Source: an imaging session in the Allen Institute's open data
# Stronger the second time: inhibitory neurons in upper visual cortex favour faint and repeated gratings

Sensory neurons are usually less active for something they have just seen. The inhibitory neurons in the upper layers of this mouse's primary visual cortex did the opposite. When a high-contrast grating had the same orientation as the one before it, 84% of them were more active than they were for a new orientation. Only 4% were less active.

A second oddity may explain the first. Two thirds of these cells preferred a faint grating to a strong one, and many were pushed below baseline by strong gratings. If adaptation weakens whatever pushes them down, a repeated grating should act like a fainter one and partly release them. Much of the session fits that reading, though not all of it.

## The circuit and the experiment

Cortical inhibitory neurons inhibit each other as well as excitatory cells. Parvalbumin (PV) cells mainly target cell bodies, and somatostatin (SST) cells mainly target dendrites. Cells expressing vasoactive intestinal peptide (VIP) inhibit SST cells and are inhibited by them in return. Earlier work found that VIP cells respond to low contrast and are suppressed by high contrast, which drives SST cells (Millman et al., 2020, PMC7591255). A stronger stimulus therefore changes which inhibitory cells are active.

Here a five-month-old female mouse expressed the calcium indicator jGCaMP8s in inhibitory neurons of all types. Eight planes, each 400 µm wide, were imaged together about 9.5 times a second. They lay 30 to 290 µm deep, spanning roughly layer 1 and layer 2/3. They held 543 cell bodies with usable signals, about 3% of which may be second views of a cell in an adjacent plane. Molecular types are unknown, so every group named below is defined by its activity.

The mouse had no task and was free to run on a disc. Over an hour it saw 1,091 drifting gratings in eight directions and shuffled order, each lasting 2 s and followed by 1 s of grey. Two contrast blocks varied contrast from 5% to 80% at a drift rate of 1 Hz. Two speed blocks varied drift rate from 1 to 15 Hz at 80% contrast. There were also 29 blank trials and six minutes of grey screen midway. The logged stimulus times were 20 s early and were shifted accordingly. The contrast, speed and direction of each trial were inferred from the order of the condition numbers, which the responses support.

A "response" is the change in fluorescence from the half second before the grating, in % ΔF/F. A "late response" covers only about the last 0.8 s. Counts of cells include only statistically reliable effects. Error bars and ± values are standard errors across trials, and grey shading in the figures marks the grating.

## Faint gratings win in all but the deepest plane

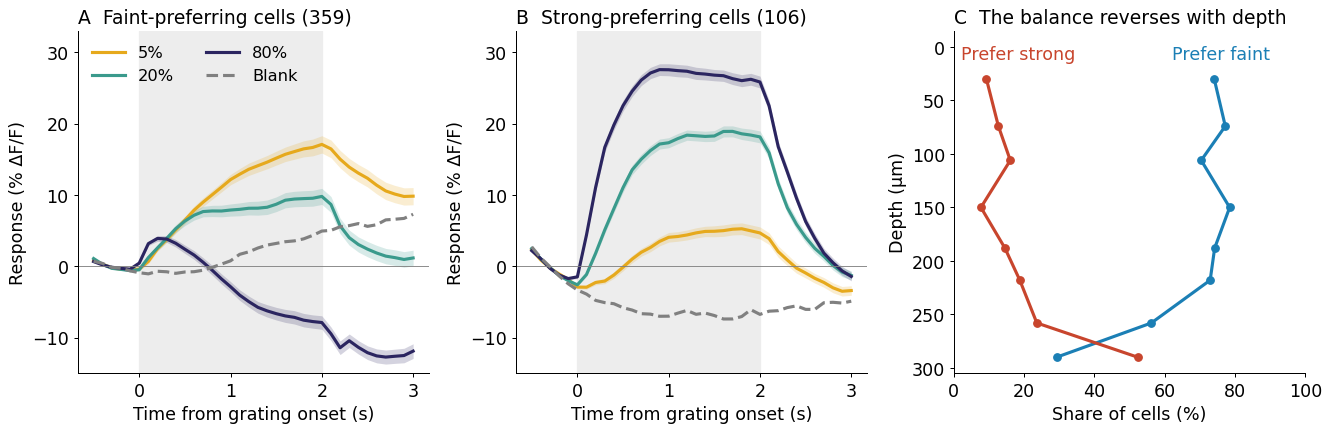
The average inhibitory cell responded more than twice as much to 5% contrast as to 80% (9.7 against 4.1% ΔF/F). Blank trials in the same blocks gave −0.5, so the response to faint gratings was more than recovery from the previous trial.

Two opposed groups made up this average. The 359 faint-preferring cells (66%) responded more at 5–10% contrast than at 80%. They averaged +12% ΔF/F at 5% contrast. At 80% they rose briefly, peaked about 0.2 s after onset and then sank below baseline (panel A). The 106 strong-preferring cells (20%) grew from +3 to +26% ΔF/F over the same range (panel B). Preferences held between the two contrast blocks, half an hour apart (r = 0.87). The split was nearly the same on trials when the mouse ran throughout (68% and 16%).

Faint-preferring cells made up 70–78% of every plane from 30 to 218 µm. Their share then fell to 56% at 258 µm and 29% at 290 µm, where strong-preferring cells reached 52% (panel C). The balance reversed within about 70 µm.

The brief rise followed by a fall suggests that faint-preferring cells receive excitation that is then overtaken by inhibition. They also appear to have a high resting level to lose: their mean signal was twice as high on the long grey screen as in the all-high-contrast speed blocks (31 against 15% ΔF/F).

This is the known VIP pattern, but it is too common here to belong to VIP cells alone, which are about a fifth of layer 2/3 interneurons (Mesik et al., 2015, PMC4460767). Other types probably share it, although imaging also favours active cells. Lamp5 and Sncg interneurons are candidates, since gratings suppress some of the former and nearly all responsive cells of the latter (Bugeon et al., 2022, PMC9279161). The front-to-back preference reported for VIP cells was not evident. The best direction at low contrast was at right angles to it, if the inferred direction labels are right.

## A repeated orientation lifts about half of the suppression

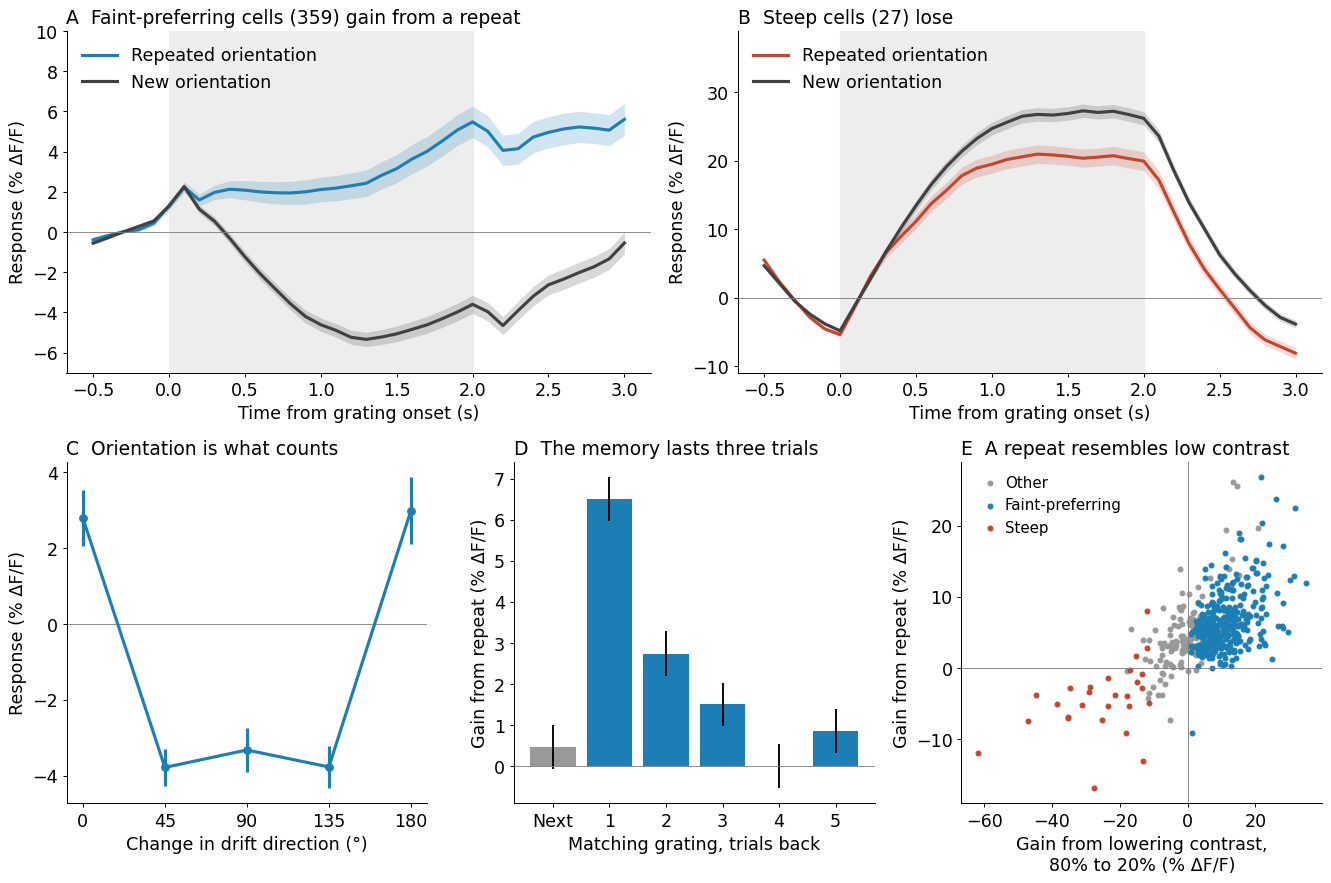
In the speed blocks, 141 of 531 back-to-back gratings happened to share the orientation of their predecessor. These repeats raised the response in 457 cells and lowered it in 20, after allowing for the stimulus itself and for running. When the repeat labels were shifted to the wrong trials, no more than a handful of cells ever showed a gain.

In faint-preferring cells a new orientation gave −3.6% ΔF/F and a repeated one gave +2.9, a gain of 6.5 ± 0.5 (panel A). Firing inferred from the calcium signal was nearly twice as high on repeats. Even so, a repeat did not excite the group. These cells were still recovering from the previous grating, and on the 14 blank trials in these blocks they rose further, by 7.6 ± 1.7% ΔF/F. Measured against a blank screen, a repeated grating suppressed them roughly half as much as a new one.

Repeated and new trials started from the same level and shared the first small rise, then separated by 0.3 s. The memory of the previous orientation showed itself only when the next grating arrived, at about the time suppression normally set in.

What the circuit retained was the orientation of the stripes. A grating drifting the opposite way was as effective as one drifting the same way, with gains of 6.3 and 6.4. A rotation of only 45° abolished the gain (panel C). Changing the drift rate between the two gratings left it intact, at 6.3.

The memory also survived other gratings in between. A match two trials back added 2.7% ΔF/F, a match three trials back added 1.5, and a match four trials back added nothing (panel D). It therefore roughly halved every 3 s and was still detectable 7 s after the matching grating had ended. A match with the next grating, which the cells could not know about, had no reliable effect.

Running does not explain this. Mean speed was similar on repeated and new trials (31 and 30 cm/s), and the gain was 8.3% ΔF/F when the mouse ran throughout. It appeared for all four orientations and in both speed blocks (5.8 and 7.4). The neuropil, the mesh of inhibitory processes around each cell, also brightened on repeats. Yet 383 cells kept their gain when that signal was subtracted in full.

The gain was smaller in the contrast blocks: 3.6 ± 0.9% ΔF/F when both gratings had at least 20% contrast. None was detected when either grating was faint. It seems to take a strong grating to lay down the memory and another to reveal it.

The likely site is an orientation-selective pathway that fatigues with use. Tuning this narrow, with indifference to direction and drift rate, points to cortical excitatory cells or their synapses. It is hard to explain by a general change in arousal, or by eye movements that follow the drift. Because order was shuffled, a repeat was not a likely event, and no prediction by the animal is needed.

## A small group of cells loses when the others gain

If adaptation makes a grating effectively fainter, each cell should react to a repeat as it reacts to lower contrast. This was broadly true. A cell's gain from lowering contrast from 80% to 20% predicted its gain from a repeat (r = 0.64; panel E above), although the two were measured in separate blocks. In faint-preferring cells a repeat did a little over half as much as that fourfold cut in contrast.

The cells that lost activity were the expected ones: 19 of the 20 were strong-preferring. The clearest case was the quarter of strong-preferring cells whose responses grew most with contrast, called steep cells here. These 27 cells were picked from the contrast blocks alone, and 22 of them lay at 188 µm or deeper. A repeat cut their response by a fifth, from 22 to 18% ΔF/F (panel B above).

A plausible circuit follows. Excitatory cells tuned to the grating drive the steep cells, perhaps SST cells, which inhibit the faint-preferring majority. Adaptation weakens that drive for one orientation, and the majority is partly released. No connection was measured, so this is a hypothesis.

Three results limit it. First, 52 of the 106 strong-preferring cells gained from a repeat, so a repeat is not simply a lower contrast. Second, the steep cells' average loss depends on correcting for the neuropil, which brightened around them. Without any correction their average did not change, and only five still showed a reliable loss. Third, at 15 Hz the steep cells responded weakly (6% ΔF/F, against 33 at 1 Hz) and lost nothing on a repeat, yet the faint-preferring cells gained at least as much as usual (9.6 ± 1.3). The widespread gain is well established, but the steep cells are unlikely to be its only source.

## Fast motion switches off cells that slow motion excites

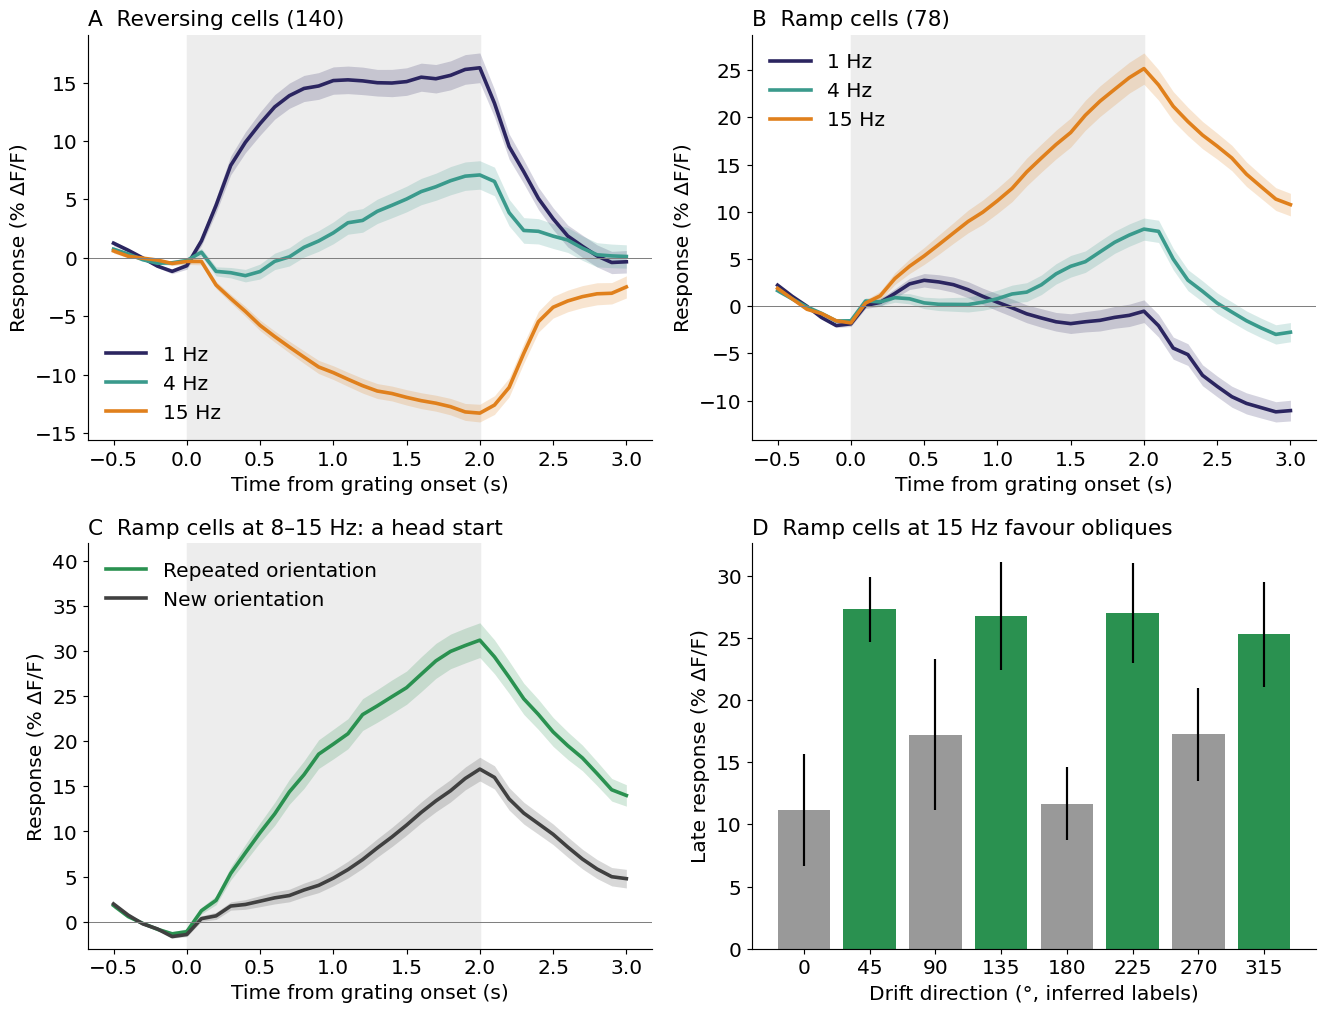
Fast drift did not act like a weak stimulus, which would have excited most cells. At 1 Hz, late responses were positive in 43% of cells and negative in 29%. At 15 Hz they were positive in 21% and negative in 53%. The mouse averaged 28 cm/s in both conditions.

A quarter of all cells (140) reversed sign, from +15% ΔF/F at 1 Hz to −12 at 15 Hz (panel A). The reversal held when cells were chosen on half the trials and measured on the rest. These reversing cells were commoner at depth, making up 7% of the plane at 30 µm, 51% at 258 µm and 31% at 290 µm. Fast gratings drove them well below their level on a grey screen, so the fall was more than the loss of a visual response.

The end of a grating also had opposite effects at the two speeds. Within a second of a 15 Hz grating ending, 68% of all cells rebounded upward. After a 1 Hz grating only 10% did, and 75% fell.

One explanation is that these cells' excitation fades at high drift rates while an inhibitory input keeps up. Alternatively, fast motion may silence the excitatory cells that sustain them at rest. Calcium signals cannot separate added inhibition from withdrawn excitation.

## Other cells build up during fast motion

Seventy-eight cells (14%) went the other way, responding at 15 Hz and doing so more than at 1 Hz. Their late response averaged +21% ΔF/F, against −1 at 1 Hz. They were commonest at 218 µm, where they made up a third of the cells. The neuropil around them showed no such preference.

The fluorescence of these ramp cells climbed throughout the fastest stimulus (panel B above). The median cell took 1.2 s to reach half its peak, and 92% peaked only as the grating ended. Much of this slowness probably belongs to the calcium signal, because the firing inferred from it reached half its peak in about 0.5 s. Some build-up remained, however. For a new orientation at 8–15 Hz, the inferred firing response grew about 1.8-fold between 0.5 and 1.5 s after onset.

The build-up could be the repeat effect unfolding within a single trial, as the suppressing pathway adapts to the grating on the screen. In that case a repeat should give the cells a head start, and it did. At 8–15 Hz, the group's time to half its peak fluorescence fell from 1.3 s for a new orientation to 0.8 s for a repeated one. The peak rose from 17 to 31% ΔF/F (panel C above), and inferred firing on repeats was already at full strength by about 0.5 s. Gradual build-up over seconds is known in VIP and PV cells, alongside decline in most SST cells (Heintz et al., 2022, PMC8873261). This session suggests that such build-up can be specific to orientation.

Unexpectedly, the ramp cells as a group favoured all four oblique directions. Late responses at 15 Hz averaged 27% ΔF/F for obliques and 14 for horizontal and vertical motion (panel D above). The bias appeared in both speed blocks and also at 4 and 8 Hz, and the other cells and the neuropil shared a weaker version of it. Horizontal and vertical orientations are over-represented in mouse visual cortex, so a guess is that obliques recruit less suppression. The alternation between neighbouring directions is solid, but calling it oblique relies on the inferred labels, and an effect of the display is not excluded.

## The gratings pace the mouse, and running lifts both groups

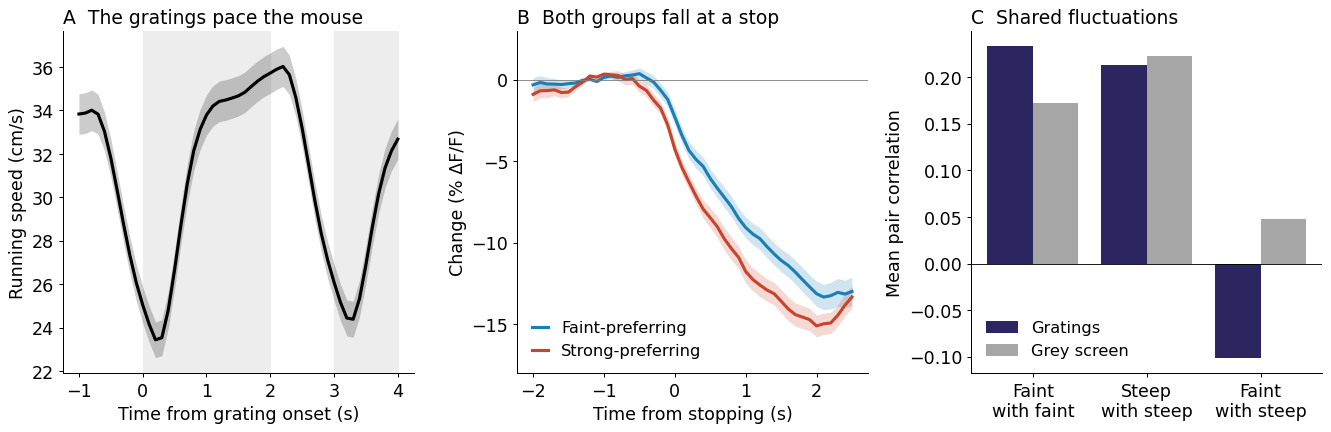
This mouse ran 71% of the time, at a median of 43 cm/s, broken by about 500 pauses that typically lasted 1.5 s. Although nothing was asked of it, its running followed the stimulus. It reached 35 cm/s in the second half of gratings of 40–80% contrast and slowed to 24 cm/s about 1.3 s after they ended (panel A). Of the stops on those trials, 47% fell in a single quarter of the cycle, 0.5 to 1.25 s after the grating disappeared.

With the average visual response removed, 91% of cells rose with running speed and 3% fell. The coupling was strongest at 258 µm, with a median correlation of 0.46 against 0.27 overall. It was weaker on the grey screen, at 0.17. In the longer pauses, of about 2 s or more, faint-preferring and strong-preferring cells both dropped by about 13% ΔF/F within 2.5 s (panel B).

Contrast thus moved the two groups in opposite directions, while running moved them together. This agrees with reports that locomotion raises VIP, SST and PV activity alike during visual stimulation (Pakan et al., 2016, PMC5030095). A shared input, perhaps neuromodulatory, is the probable cause. Running cannot account for the preference for faint gratings, because the mouse ran faster at high contrast, when those cells were least active.

## Most cells fluctuate together, but the steep cells stand apart

One common fluctuation carried 28% of the activity left unexplained by the average visual response, and 96% of cells followed it in the same direction. Present and recent running predicted about a third of this fluctuation in held-out stretches of the recording. The rest may reflect arousal, but no pupil or eye measurements were available. Shared activity spanned the field: pairs of cells correlated at 0.18 when less than 50 µm apart sideways and still at 0.14 beyond 300 µm.

The steep cells stood apart from it. With stimulus and running accounted for, faint-preferring cells varied together from trial to trial (mean pair correlation 0.23), and so did steep cells (0.21). Pairs drawn from the two groups correlated at −0.10 (panel C above), whereas the other strong-preferring cells moved with the faint-preferring ones (+0.14). On the grey screen the faint-preferring and steep groups each stayed coherent, but their opposition disappeared (+0.05).

Mutual inhibition engaged by visual drive would produce this pattern, as would an unmeasured input acting oppositely on the two groups. The opposition is fragile, though. It shrinks to between −0.03 and −0.08 once the preceding grating is allowed for, and without the neuropil correction the value during gratings is +0.04. The weaker conclusion holds either way: each group shares far more of its variability internally than with the other.

## What this adds up to

In this one mouse, which was running most of the time, most upper-layer inhibitory cells were excited by faint gratings and held down by strong ones, less so when the orientation repeated. Their activity carried a memory of orientation lasting several seconds, and cells in the two deepest planes weighed contrast and speed differently from those above them. A single passive session says nothing about how learning changes these properties.

The effect on excitatory cells was not recorded and depends on whom the released cells contact. If they inhibit excitatory cells, their gain would deepen adaptation to a repeated pattern. If they mainly inhibit other interneurons, it would offset adaptation and keep a persistent pattern represented. Identifying the molecular types of the steep cells, and silencing them during repeats, would test the circuit proposed here.

